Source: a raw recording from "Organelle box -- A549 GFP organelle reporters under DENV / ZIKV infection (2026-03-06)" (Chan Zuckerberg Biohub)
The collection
Live A549 human lung adenocarcinoma cells, each well carrying one GFP-tagged organelle marker, were imaged in 3D every 6 h on a spinning-disk confocal in two uninfected wells, a dengue-infected well and a Zika-infected well. It was made to follow organelles and cell state over time with and without virus. With this marker there are 17 uninfected, 9 dengue and 8 Zika fields.

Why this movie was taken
It is one uninfected control field, from well B6, to compare with the infected fields. Left: GFP-tagged PEX3, a peroxisome marker, as the archive's maximum projection, which may miss part of the cells' depth; gamma 0.7, fixed contrast, brightest parts can saturate. Right: label-free phase reconstructed from brightfield, one plane. There is no nuclear, membrane or infection channel. Scale 0.353 µm per pixel. Only 4 frames, at 0, 6, 12 and 18 h after the first; filming of the experiment began a few hours after virus was added to the infected wells. Cells can move, divide or detach unseen between frames. Bleaching, drift and focus are uncorrected, and fields of one well may overlap. The field was not chosen for any event.

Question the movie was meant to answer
Without virus, do the distribution and brightness of the peroxisome signal, and the number, shape and arrangement of the cells, change or stay the same over 18 h?

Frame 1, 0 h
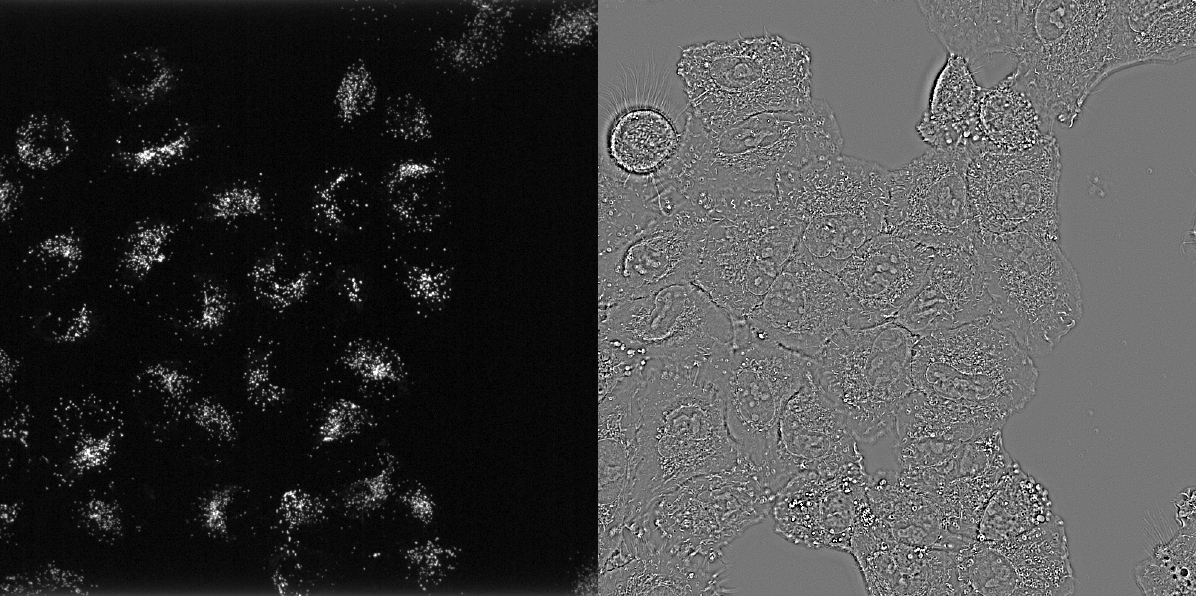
These A549 cells, an epithelial line from a lung adenocarcinoma, form a cohesive sheet with free edges, and cell-free substrate still lies beside it. Each carries GFP-tagged PEX3, a peroxisomal membrane protein that, in other work, docks PEX19 to insert further membrane proteins. Peroxisomes oxidise very-long-chain fatty acids, break down peroxide and host the antiviral adaptor MAVS. Microtubule transport, growth and fission, and pexophagy set their position and number. Flavivirus capsids have been reported to bind PEX19 and to reduce peroxisome number, although a Zika capsid that cannot bind PEX19 still reduces it, so the link between the two is unsettled (PMC8874546). This uninfected well shows how much the population changes through growth and crowding alone.

At the start, the marker sits in many separate puncta with little diffuse signal, as expected of peroxisomes with PEX3 properly inserted. Most cells gather them into a cap or crescent beside the nucleus, probably around the microtubule-organising centre, with a few scattered outward. Amount and clustering differ between neighbours, so variation exists without virus.

Most cells are flat and spread, with visible nuclei and nucleoli. One has rounded up on radiating retraction fibres, its peroxisomes ringing a darker centre; it is probably in mitosis, though a detaching cell could look similar. Two compact cells at the sheet's upper margin could be recent daughters, but their division was not seen.

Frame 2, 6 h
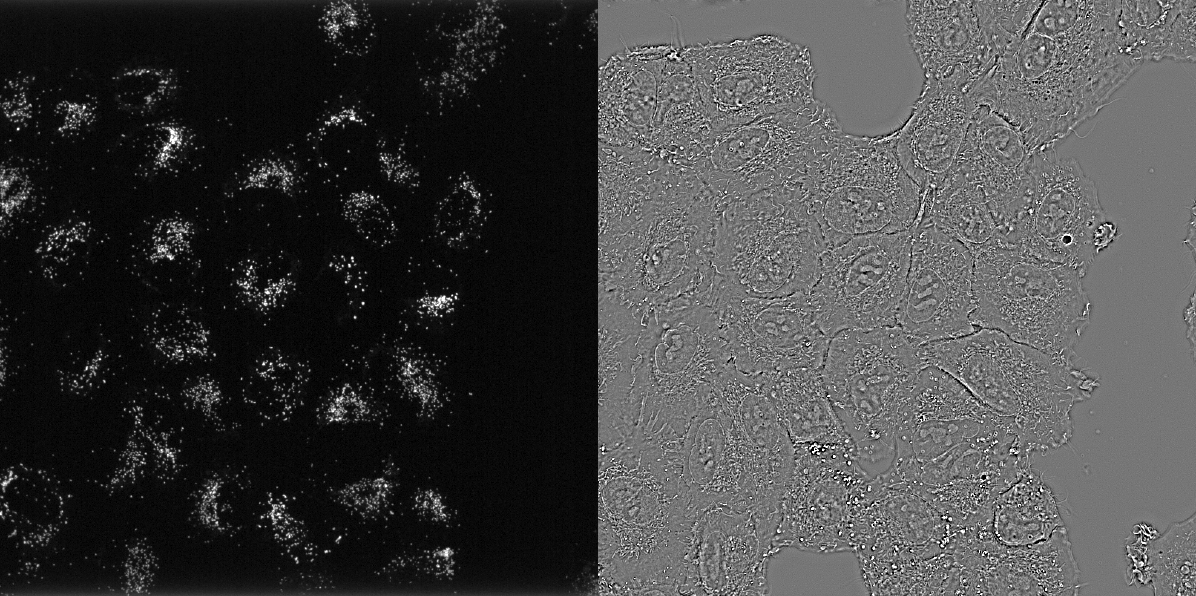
The sheet keeps spreading and probably proliferating, while its peroxisomes are rearranged more than they change in amount. The rounded cell is gone. Flat cells now lie side by side in its place, over two neighbouring PEX3 clusters, which favours the mitosis reading, although the division fell between frames and migration could also have brought cells there. The two compact cells at the upper margin have flattened into the sheet. Their dense peroxisome patches have opened into a perinuclear arc and a looser group, as expected when cells re-spread after division or adhesion. Cells have also advanced into the upper clearing.

Most cells keep separate puncta on one side of the nucleus at similar brightness. In one, a crescent has become a loose ring, probably through microtubule transport and cell reshaping. A mid-sheet cell with strikingly few peroxisomes still has few, now strung out in a row, so low abundance alone does not indicate infection.

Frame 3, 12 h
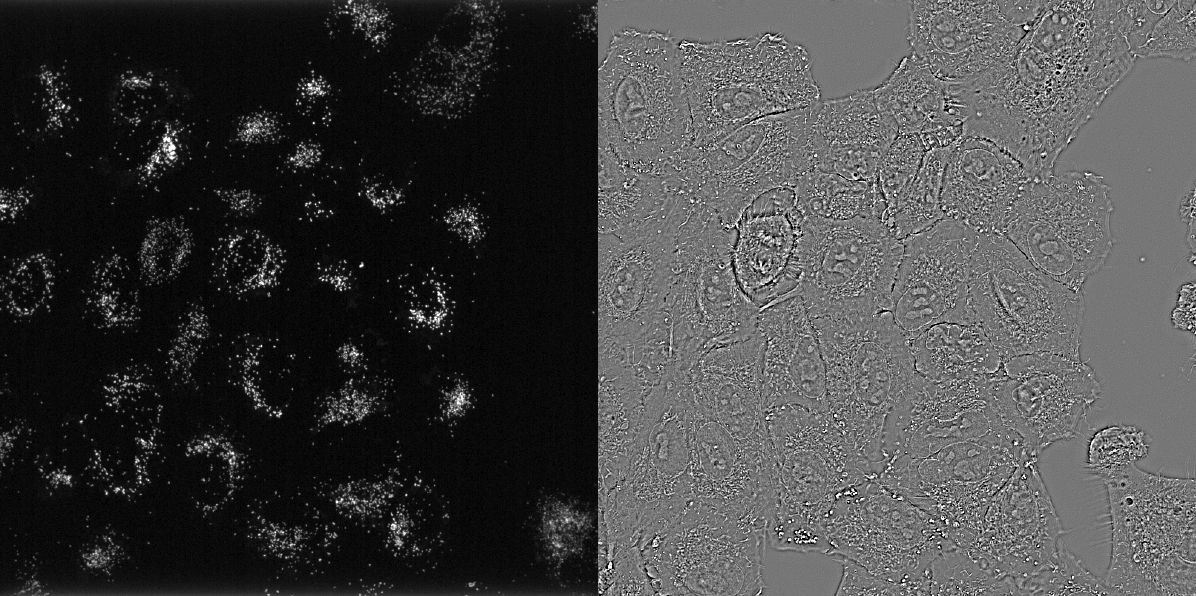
Division probably continues, and the sheet packs tighter in the middle while its peroxisomes keep rearranging. Among the flat cells, one has drawn in and rounded, pulling a gap from its neighbours. Its PEX3 puncta are now fine, dimmer than in most cells and spread all round an oval shell with a darker centre, much like the rounded cell at 0 h. This suggests mitosis, with interphase clustering lost before the peroxisomes are shared, though without a DNA marker that is a guess. In HEK293 and HeLa cells, mitotic peroxisomes instead gather in two clusters at the spindle poles (PMC2633614). No such pair stands out here, so either A549 cells disperse them more or the cell is caught before poles are used.

Between it and the upper clearing, several smaller cells carry compact clusters where there were fewer, larger crescents, consistent with unseen divisions, though migration could contribute. Two sparse groups now lie near the earlier low-peroxisome cell, so its identity is uncertain. The upper clearing has narrowed further.

Elsewhere, caps and rings interchange at similar brightness, with no general loss of puncta. Beyond the sheet's edge, a vacuolated cell has moved further into view, its peroxisomes dense and hazy. A rough, rounded body against it carries no PEX3 signal above background. Shrivelled bodies without PEX3 lay beside that cell earlier, so this is more likely a dying cell or its remains than a low expresser.

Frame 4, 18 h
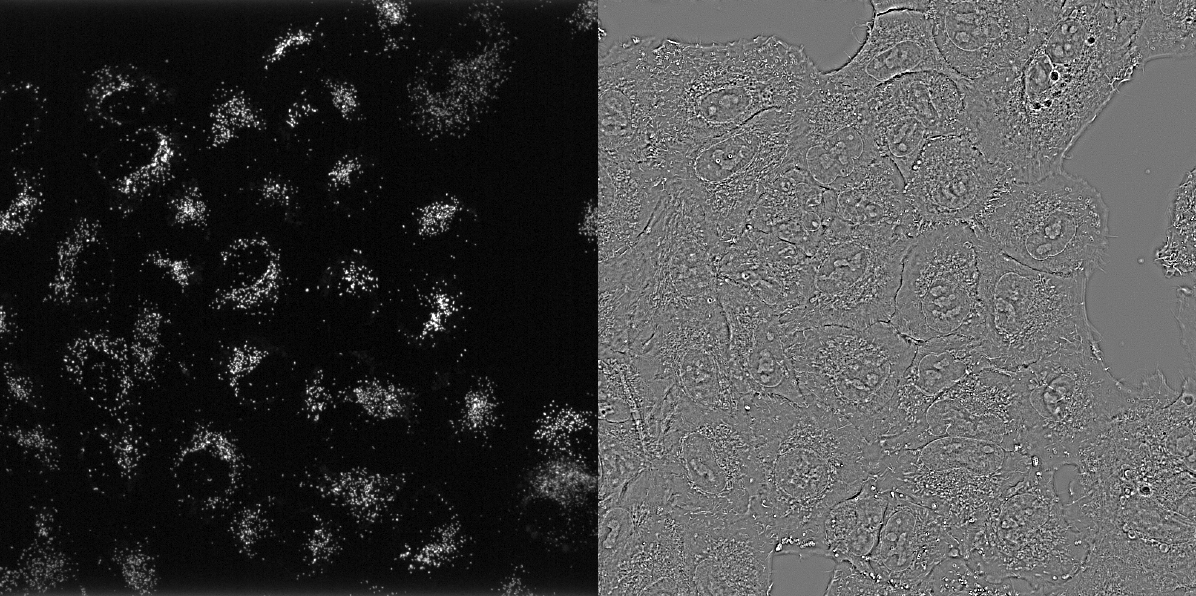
The cell that rounded at 12 h has very probably divided. Flat cells fill its place, and two compact PEX3 clusters lie about 22 µm apart where its dispersed shell was, as expected if daughters inherit peroxisomes and regather them around re-formed microtubule arrays. Each cluster carries nearly as much signal as the whole shell did. Peroxisomes may have been added since, or the projection may have missed part of the tall rounded cell. The split itself was not seen, so a neighbour moving in remains possible.

Elsewhere, cells keep closing the substrate. One has moved into the upper clearing, and the sheet now meets the vacuolated cell that came in from its lower right, leaving only a small hole. The PEX3-negative body there is no longer distinguishable; it may have detached or been covered.

Peroxisomes still rearrange as separate puncta: one long crescent has drawn into a cap, and a ring has opened into an arc, probably as microtubules and nuclei shift. The large upper cell, which appears binucleate, keeps fine, scattered puncta about 60% as bright as those elsewhere, a stable cell-to-cell difference.

Over 18 h without virus, cells spread from about two-thirds to nearly nine-tenths of the field. Total PEX3 signal rises by about a fifth, mostly since 12 h, while the number of puncta per area of sheet and the brightness of each hold steady. Peroxisomes therefore appear to increase along with the cells, keeping their punctate form.

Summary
Peroxisomes in these A549 cells form a mobile population whose placement follows cell shape and, probably, the microtubule array. PEX3 marks them mostly as separate puncta throughout, in caps, arcs or rings beside or around the nucleus. At 0 h a cohesive sheet borders open substrate, and one rounded cell on retraction fibres holds its peroxisomes as a shell. By 6 h flat cells occupy its place, two compact marginal cells have spread, and cells have advanced into the upper clearing. At 12 h another cell has rounded within the sheet, with fine puncta dispersed around a darker centre. By 18 h flat cells and two compact clusters lie there. Both sequences fit division with peroxisomes shared between daughters, although neither split was seen. Meanwhile the sheet packs more tightly, and by 18 h it has met a vacuolated cell that moved in from its lower right. Caps and rings interchange over hours. Total peroxisome signal rises as cells fill the field, while the number of puncta per area of sheet stays level.

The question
Without virus, the peroxisomes' punctate form and approximate brightness persist from 0 to 18 h, while their arrangement within cells changes at every interval. Cells cover about 66, 75, 79 and 87% of the field at the four times. Total PEX3 signal is flat to 6 h and about a fifth higher by 18 h, but resolvable puncta stay near 70 per 1,000 µm² of sheet, and their median brightness varies by less than 10%. Two other uninfected fields, one from this well and one from another, also keep density and brightness fairly steady as they fill. Cells become more numerous and crowded, especially at 12 and 18 h, through probable division plus entry from outside. Most stay flat; rounding is transient where it can be followed. The movie answers the question partly. Arrangement, shape and crowding are clear in all four frames, and saturation is negligible, but focus and bleaching are uncorrected, and dense caps hide some puncta. Cell number cannot be separated into division, migration and loss at 6 h spacing. This field alone cannot reveal a viral effect.

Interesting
1. The cells rounded at 0 and 12 h hold peroxisomes as a peripheral shell, and compact clusters occupy the second site afterwards. Mitosis may exclude peroxisomes from the spindle region and divide them by dispersal, unlike the spindle-pole clusters reported in HEK293 and HeLa cells (PMC2633614). Confidence is moderate; rounding geometry alone could produce a shell. Imaging DNA, tubulin and PEX3 every few minutes would test this.

2. The large upper cell shows two touching nuclei beside one shared peroxisome crescent from 6 h, and its puncta stay about 60% as bright as those elsewhere. Vesicles near its nuclei, small at 12 h, are conspicuous at 18 h. Failed cytokinesis or fusion could make it binucleate, and low marker expression or senescence could dim its puncta. The dimness is fairly certain, its cause is not. Membrane and DNA labels, senescence markers and PMP70 or catalase staining would help.

3. Some cells low in the sheet carry conspicuous refractile granules from 0 to 12 h, which are less obvious at 18 h. These could be lipid droplets consumed partly by peroxisomes, or lamellar bodies, since A549 cells resemble alveolar type II cells. Confidence is low because focus and movement matter. Lipid-droplet and LAMP3 labels, with ACOX1 inhibition, would distinguish these.

